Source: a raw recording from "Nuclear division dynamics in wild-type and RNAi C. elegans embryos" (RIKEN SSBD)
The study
A collection of 3D time-lapse recordings of early C. elegans embryos, wild type or with one gene silenced by RNAi, made to measure nuclear division dynamics.

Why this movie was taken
It is one recording of the collection, not chosen for what it shows, and may be uneventful. The embryo was treated by RNAi against sas-4 (F10E9.8), a gene known generally to encode a centriole protein. Imaging is label-free DIC: there is no fluorescent marker, and grey levels reflect optical relief and texture. The six panels are six focal planes of the same embryo, 3.5 µm apart, in reading order, so a nucleus can pass from one panel to the next. Scale 0.158 µm per pixel. There are 180 frames, 40 s apart, from 0 to 119.3 min. Time since fertilisation is not recorded, and anterior is not marked. Frames were shrunk and each divided by its median brightness, so overall brightness changes over time cannot be interpreted. The 27 missing frames are black and are not events. No untreated embryo is shown alongside.

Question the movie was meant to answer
When and where do nuclei and cells divide in this sas-4 RNAi embryo, if they do, and how does this compare with wild-type recordings?

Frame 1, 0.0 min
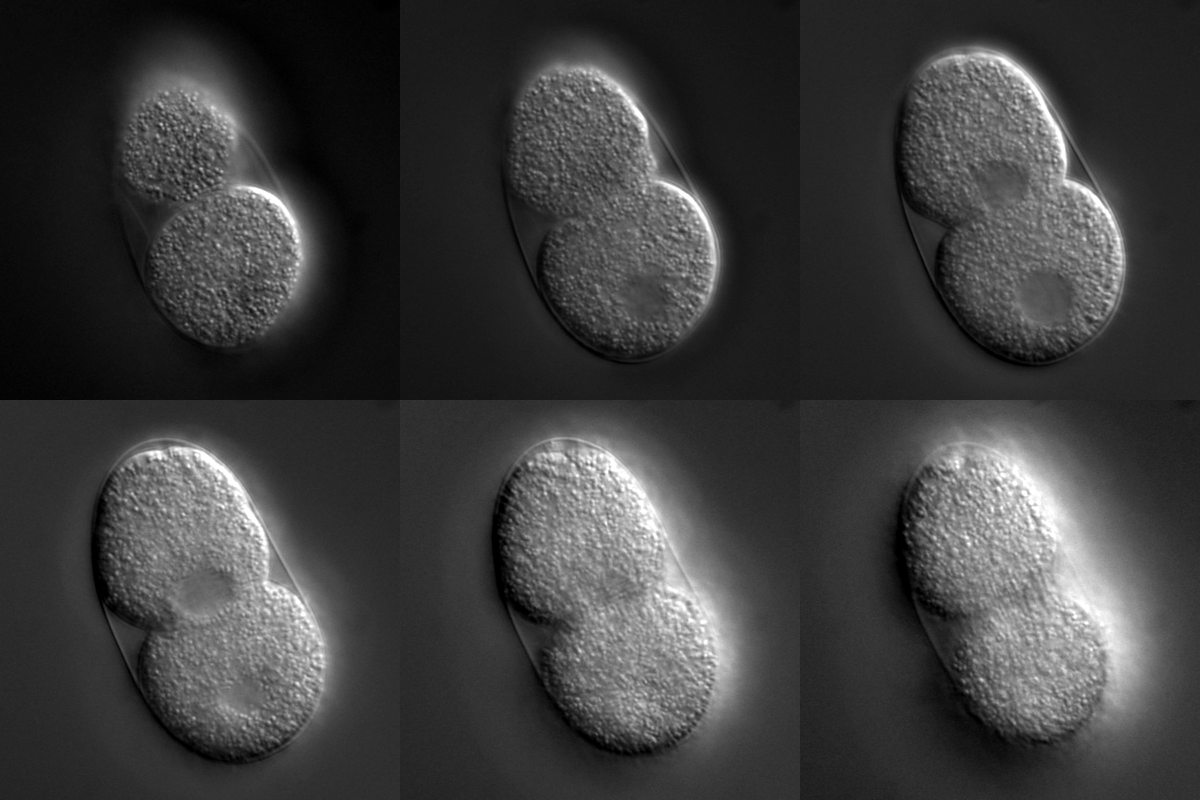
This is an early *C. elegans* embryo inside its eggshell, its cytoplasm packed with yolk granules that give the DIC texture. Nuclei exclude those granules and so appear as smooth discs. Normally, the sperm supplies two centrioles. They organise centrosomes that draw the pronuclei together and build a bipolar spindle, and must duplicate once per cycle so that each daughter can do the same. SAS-4 is needed to assemble new centrioles. In other sas-4 depletion work, sperm-derived centrioles usually support the first division, but the daughters, each inheriting one centriole, form monopolar spindles. This movie can test whether that happens here.

The embryo now has two broad lobes separated by a deep constriction, with one nucleus per lobe: one beside the constriction, the other toward the far end. Both have smooth, intact outlines, so neither is in mitosis. I see no convincing membrane across the neck in the middle planes, so this is probably a one-cell embryo in pseudocleavage, a transient cortical contraction, with the maternal pronucleus migrating toward the paternal one. On that reading, the far-end nucleus marks the posterior. A two-cell embryo remains possible; pronuclear meeting and furrow relaxation would exclude it. Nothing yet reveals a centriole defect.

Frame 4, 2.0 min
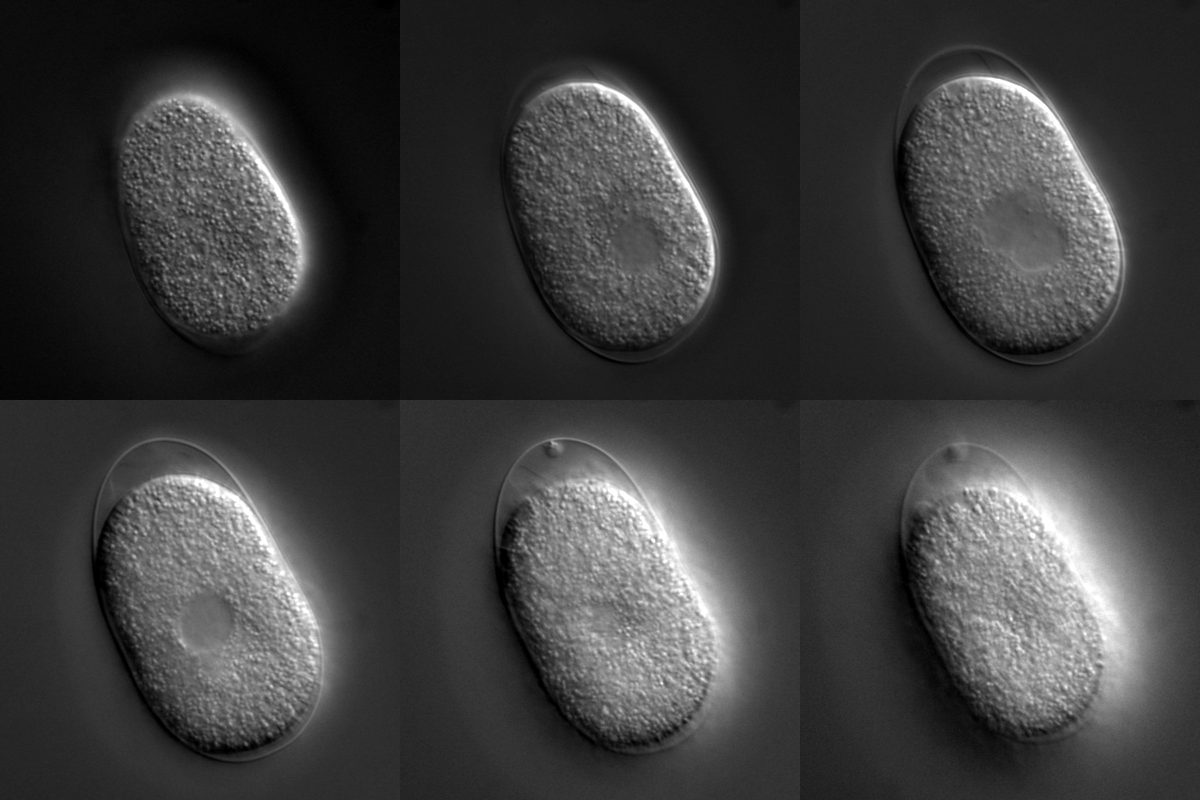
The two pronuclei have met and the pseudocleavage furrow has relaxed, confirming a one-cell embryo and ruling out the two-cell alternative. By 0.7 min the nucleus beside the neck had moved several micrometres into the far lobe and lay against its partner as the constriction flattened. By 2.0 min the pair is pressed together nearer the cell centre, spanning several focal planes, so centration has probably begun.

A small body, probably a polar body, lies under the shell at the opposite end, where the cell has drawn back, supporting that end as anterior and the paternal pronucleus as posterior. In wild type, dynein pulls the maternal pronucleus along microtubules from the sperm centrosomes, then centres the pair. The fast meeting suggests a working sperm-derived aster, as expected if sperm centrioles escaped depletion. DIC does not resolve centrosomes here, and both outlines still look intact, so mitosis has not visibly begun.

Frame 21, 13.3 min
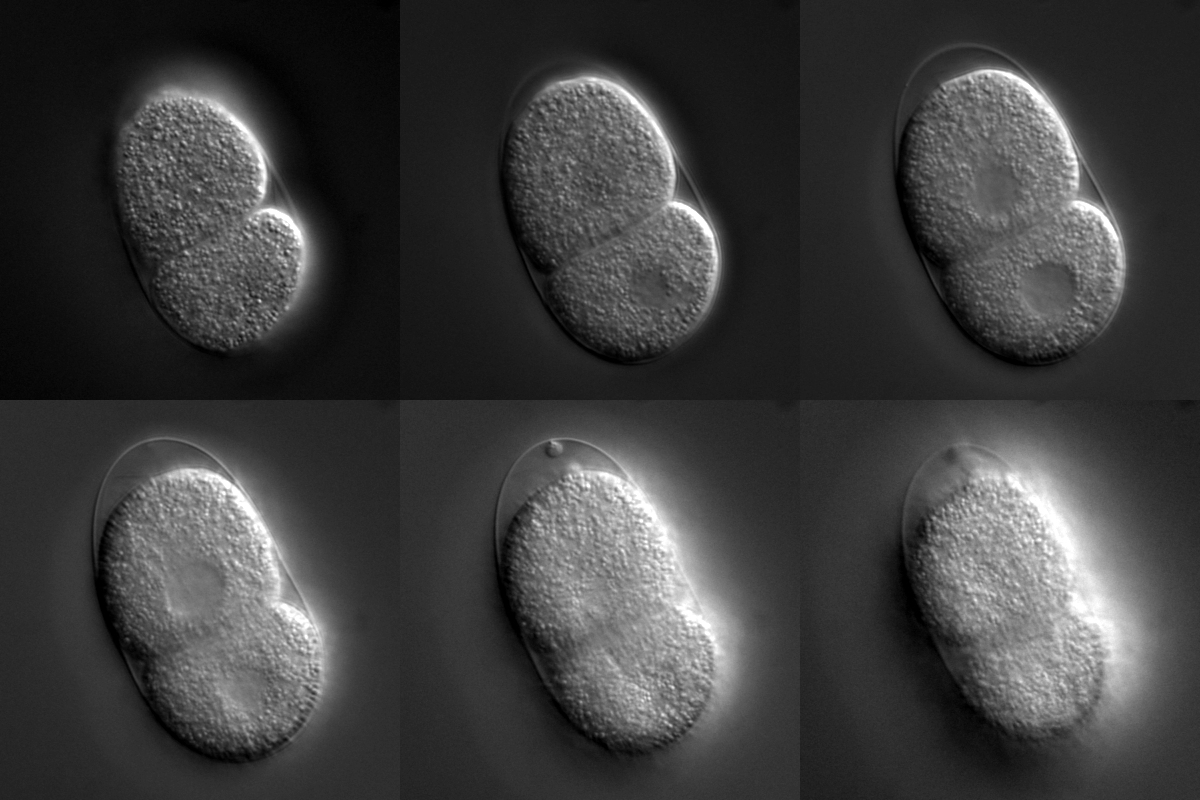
The zygote has completed its first mitosis and divided unequally into a larger anterior cell, AB, and a smaller posterior cell, P1. The joined pronuclei reached the cell centre by 4.0 min and lost their outlines at about 4.7 min, leaving a granule-poor zone that stretched along the long axis, where the spindle lay. From about 7 min a furrow cut in across that zone, nearer the posterior end. By 10.0 min a boundary separated the cells and small nuclei were already re-forming; each cell now has one enlarged, smooth nucleus.

Two nuclei at opposite ends of one division axis imply a bipolar spindle, so two working poles were present, as expected if sperm centrioles escaped depletion. The posterior furrow suggests that cortical forces, stronger posteriorly in wild type, displaced the spindle. The pace resembles published wild-type first divisions. This division therefore cannot reveal failed centriole duplication; AB and P1 will test it when they assemble their spindles.

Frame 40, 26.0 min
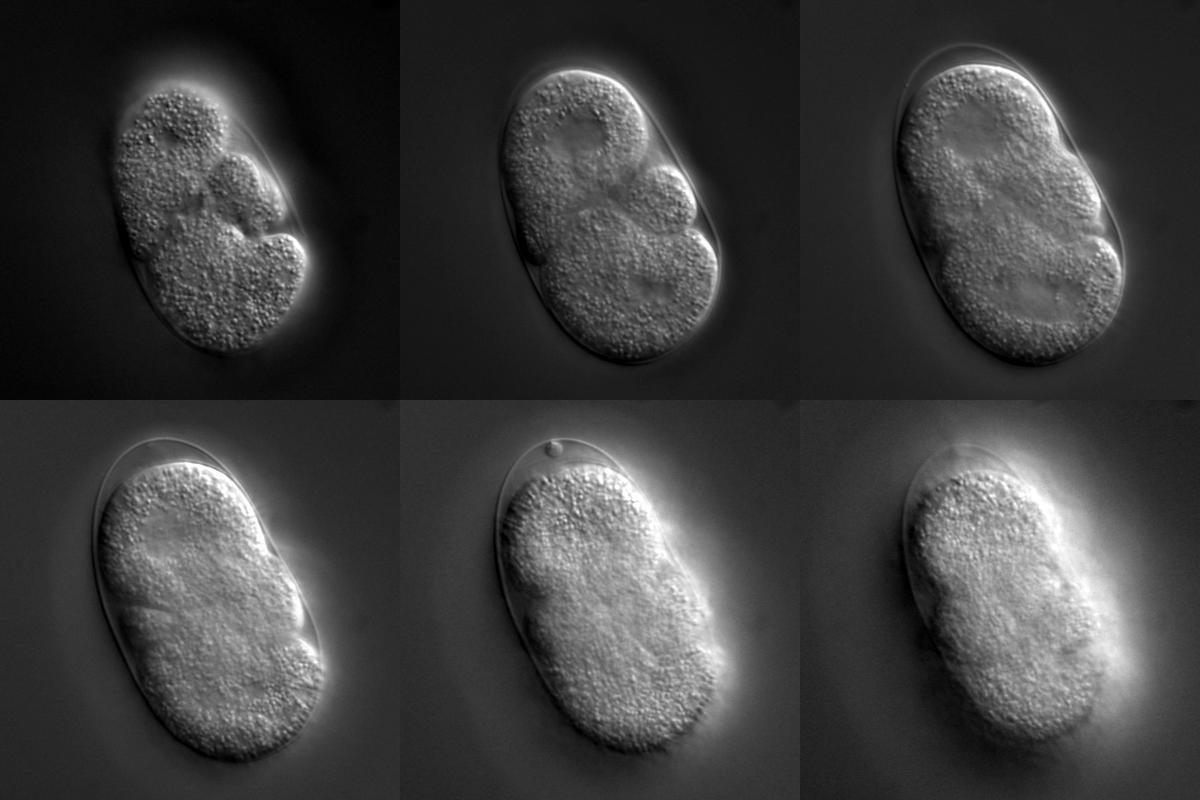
AB and P1 have entered their second mitosis, and neither division looks like a normal bipolar one. The asynchrony is preserved: AB has lost its nuclear outline by 20.0 min, while P1's nucleus stays intact, higher in the stack, and fades by 22.0 min. As in wild type, AB leads by a few minutes, so the cell-cycle clock seems largely unaffected.

AB's cortex then becomes contractile. A small lobe bulges beside P1 at 24.0 min and is deeply indented by 26.0 min, yet I see only one clear zone in AB, near its anterior end, and no convincing nucleus in the lobe. This suggests furrowing without two separated chromosome sets, as expected if one centriole per cell built a monopolar spindle. A normal ABp with its nucleus hidden between planes is not excluded.

P1's clear zone is stretched across the embryo rather than along its long axis, where wild-type P1 aligns its spindle. DIC cannot count poles, so nuclear re-formation is the next test.

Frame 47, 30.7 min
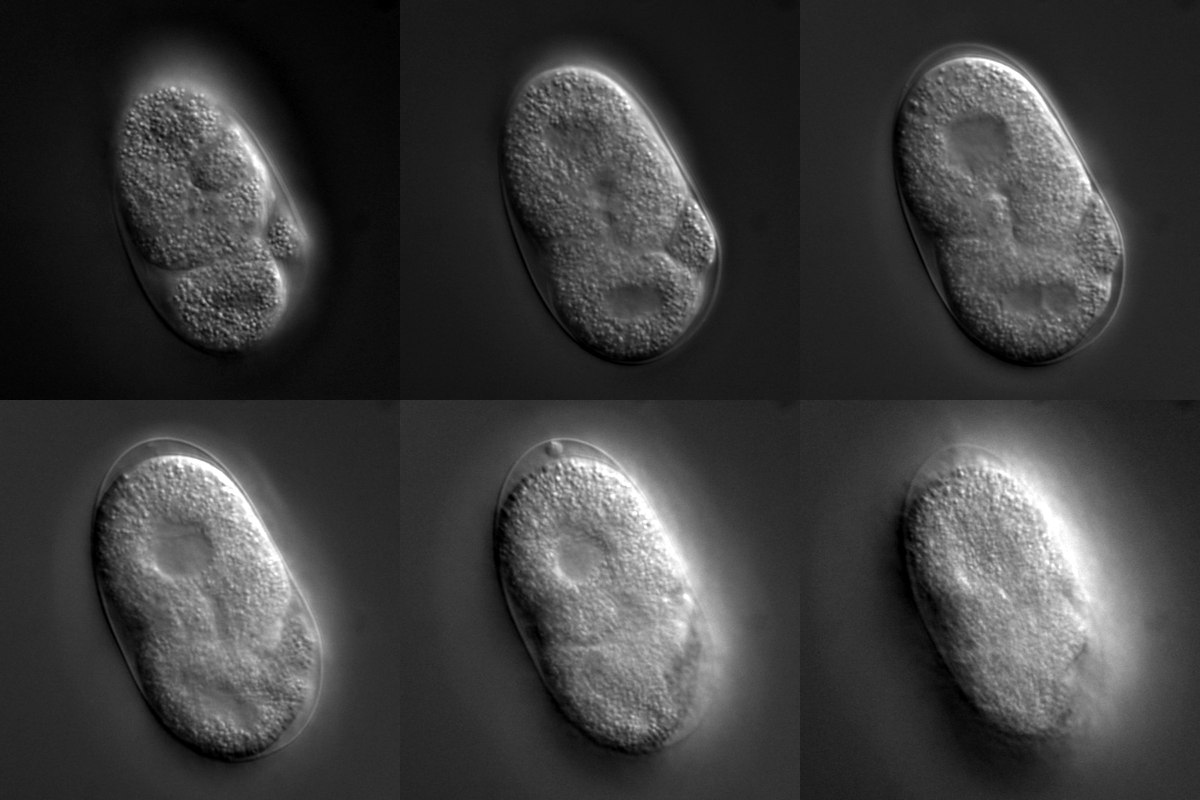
AB is failing cytokinesis and re-forming one large nucleus, the outcome expected from a monopolar spindle. Its cortex stays contractile, with deep clefts and rounded lobes through 29.3 min, but these largely flatten by 30.7 min, leaving a short internal cleft. Meanwhile a single smooth nucleus becomes sharp and rounds up in anterior AB, spanning several planes. This makes the earlier ABp alternative unlikely. All the replicated chromosomes have probably ended up in one nucleus, doubling ploidy, though DIC cannot show DNA content. A smooth disc near the upper surface is probably a relaxing lobe, but a small extra nucleus is possible.

P1 also fails to place nuclei apart: its clear zone, scalloped from about 28 min, condenses into transversely arranged compartments that touch each other, two of them distinct in one middle plane by 30.7 min. Chromosomes scattered around a single pole could produce this, though a weak bipolar separation remains possible. From about 27.3 min a small granular wedge appears between P1 and AB, with no visible nucleus; it is probably cytoplasm pinched off P1. Cortical contraction and mitotic exit thus proceed without widely separated daughter nuclei.

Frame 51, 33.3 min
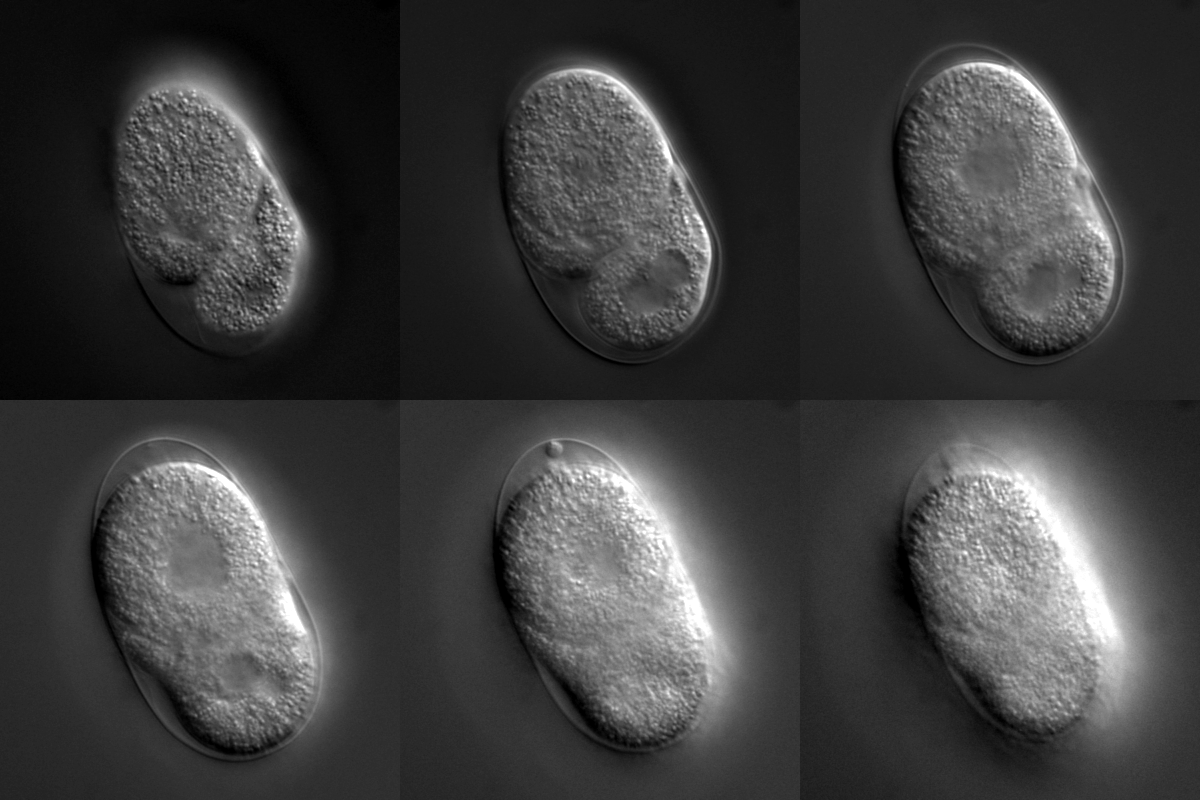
Both failed cytokineses are now reversing, leaving AB and P1 as two undivided cells. AB's internal cleft regresses after 32.0 min and is gone by 33.3 min. The disc near its upper surface shrinks away with it, favouring a relaxing lobe over an extra nucleus. The granular wedge, separated from P1 by a boundary until about 32.7 min, is continuous with it by 33.3 min. It was therefore probably an incompletely cut furrow product that P1 has reabsorbed, without a visible nucleus.

P1 also shifts toward the wedge and draws away from the opposite shell. Its two touching compartments become plainer by 32.0 min and stay side by side as the cell moves, so P1 now carries a bilobed nucleus or two adjoining nuclei in one cytoplasm. It has gained nuclear compartments without gaining cells.

AB's nucleus has moved toward the cell's middle, and its outline softens from 32.7 min, about 13 minutes after its last breakdown. AB is probably starting another mitosis, suggesting that the cell-cycle clock runs on without division.

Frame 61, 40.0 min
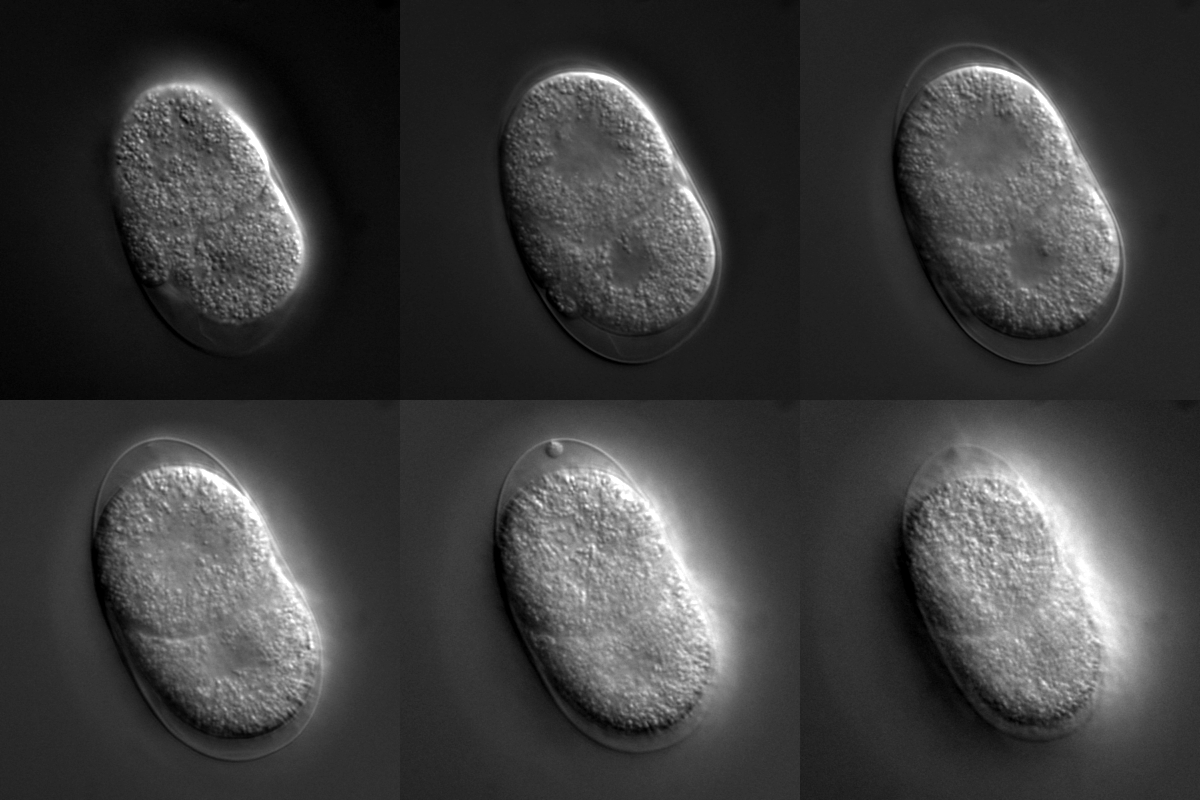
AB and P1 have both entered a third round of mitosis, each still undivided, so the cell-cycle clock continues after failed cytokinesis. AB's envelope is no longer distinct by 34.7 min, and its chromosomes now lie somewhere in a broad, diffuse clear zone toward the anterior. P1's paired compartments move deeper in the embryo, remain distinct at 36.7 min, then give way to one blurred clear zone by 38.0 min. P1 thus trails AB by roughly 3 minutes, so the asynchrony survives.

The two compartments therefore share one mitotic cytoplasm, and their chromosomes probably join a single spindle. P1's clear zone shrinks by 40.0 min into a small patch higher in the stack and nearer AB. It shows no clear elongation, consistent with another monopolar spindle, but poles are not visible.

The cells also press together along a smoother boundary as the lateral notch fills, leaving a small bleb at its edge. No new furrow has appeared; cytokinesis is the next test.

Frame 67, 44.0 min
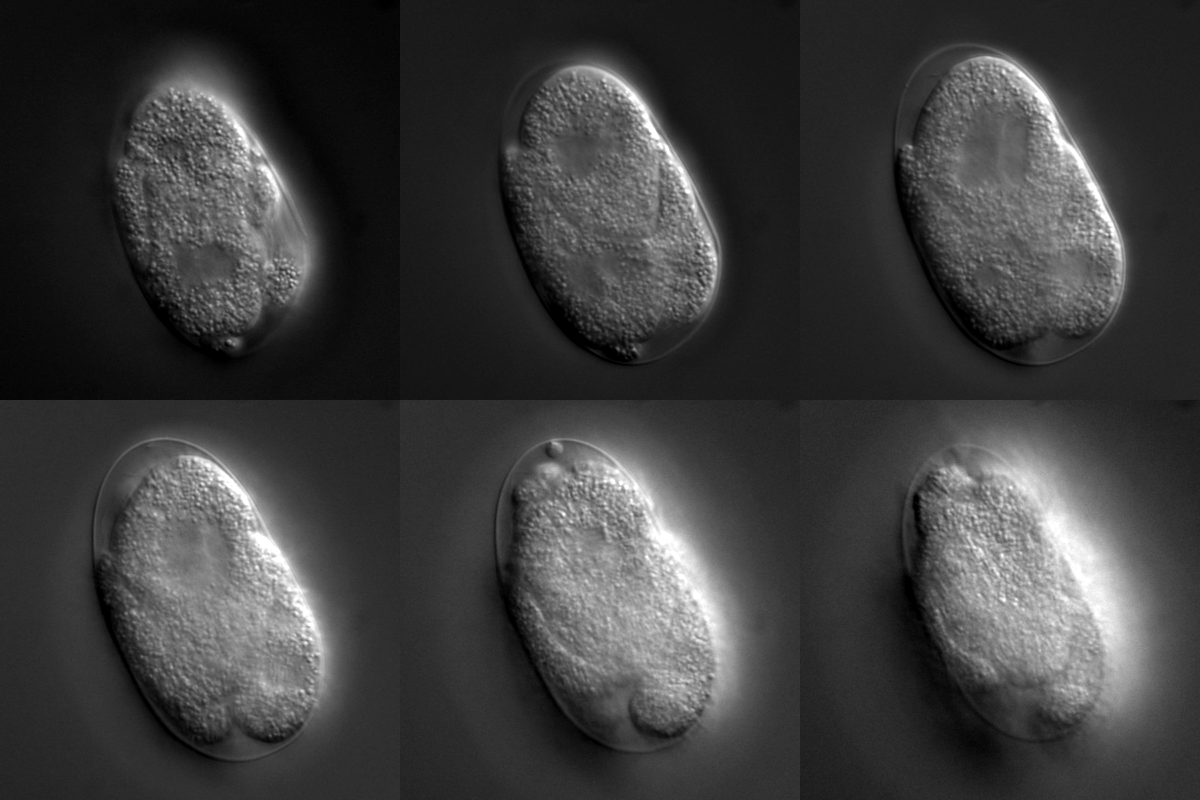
P1 is again attempting cytokinesis, and this time its furrowing precedes strong contraction in AB, although AB entered mitosis first. P1's clear zone spreads across the embryo by 41.3 min. A side lobe then bulges out at 42.0 min, and a cleft from the posterior end deepens around it by 44.0 min. A smooth disc, probably a re-forming nucleus, appears near the upper surface in the main part of P1 from 43.3 min. A fainter smooth patch lies in the lobe about two planes (7 µm) deeper, so two separated nuclei are possible. That would favour a bipolar spindle over the monopolar one I suggested at 40.0 min, but the furrow could still regress.

AB's clear zone enlarges and shows pale lengthwise bands from 43.3 min. They could be chromosome plates seen edge-on in a transverse spindle, or folds in a re-forming, lobed nucleus. AB's cortex notches and blebs at the anterior end, consistent with late mitotic exit. Its mitosis seems prolonged, about 9 minutes, perhaps because spindle defects delayed anaphase through the checkpoint, as monopolar spindles activate it in zyg-1-depleted two-cell embryos [PMC13104992].

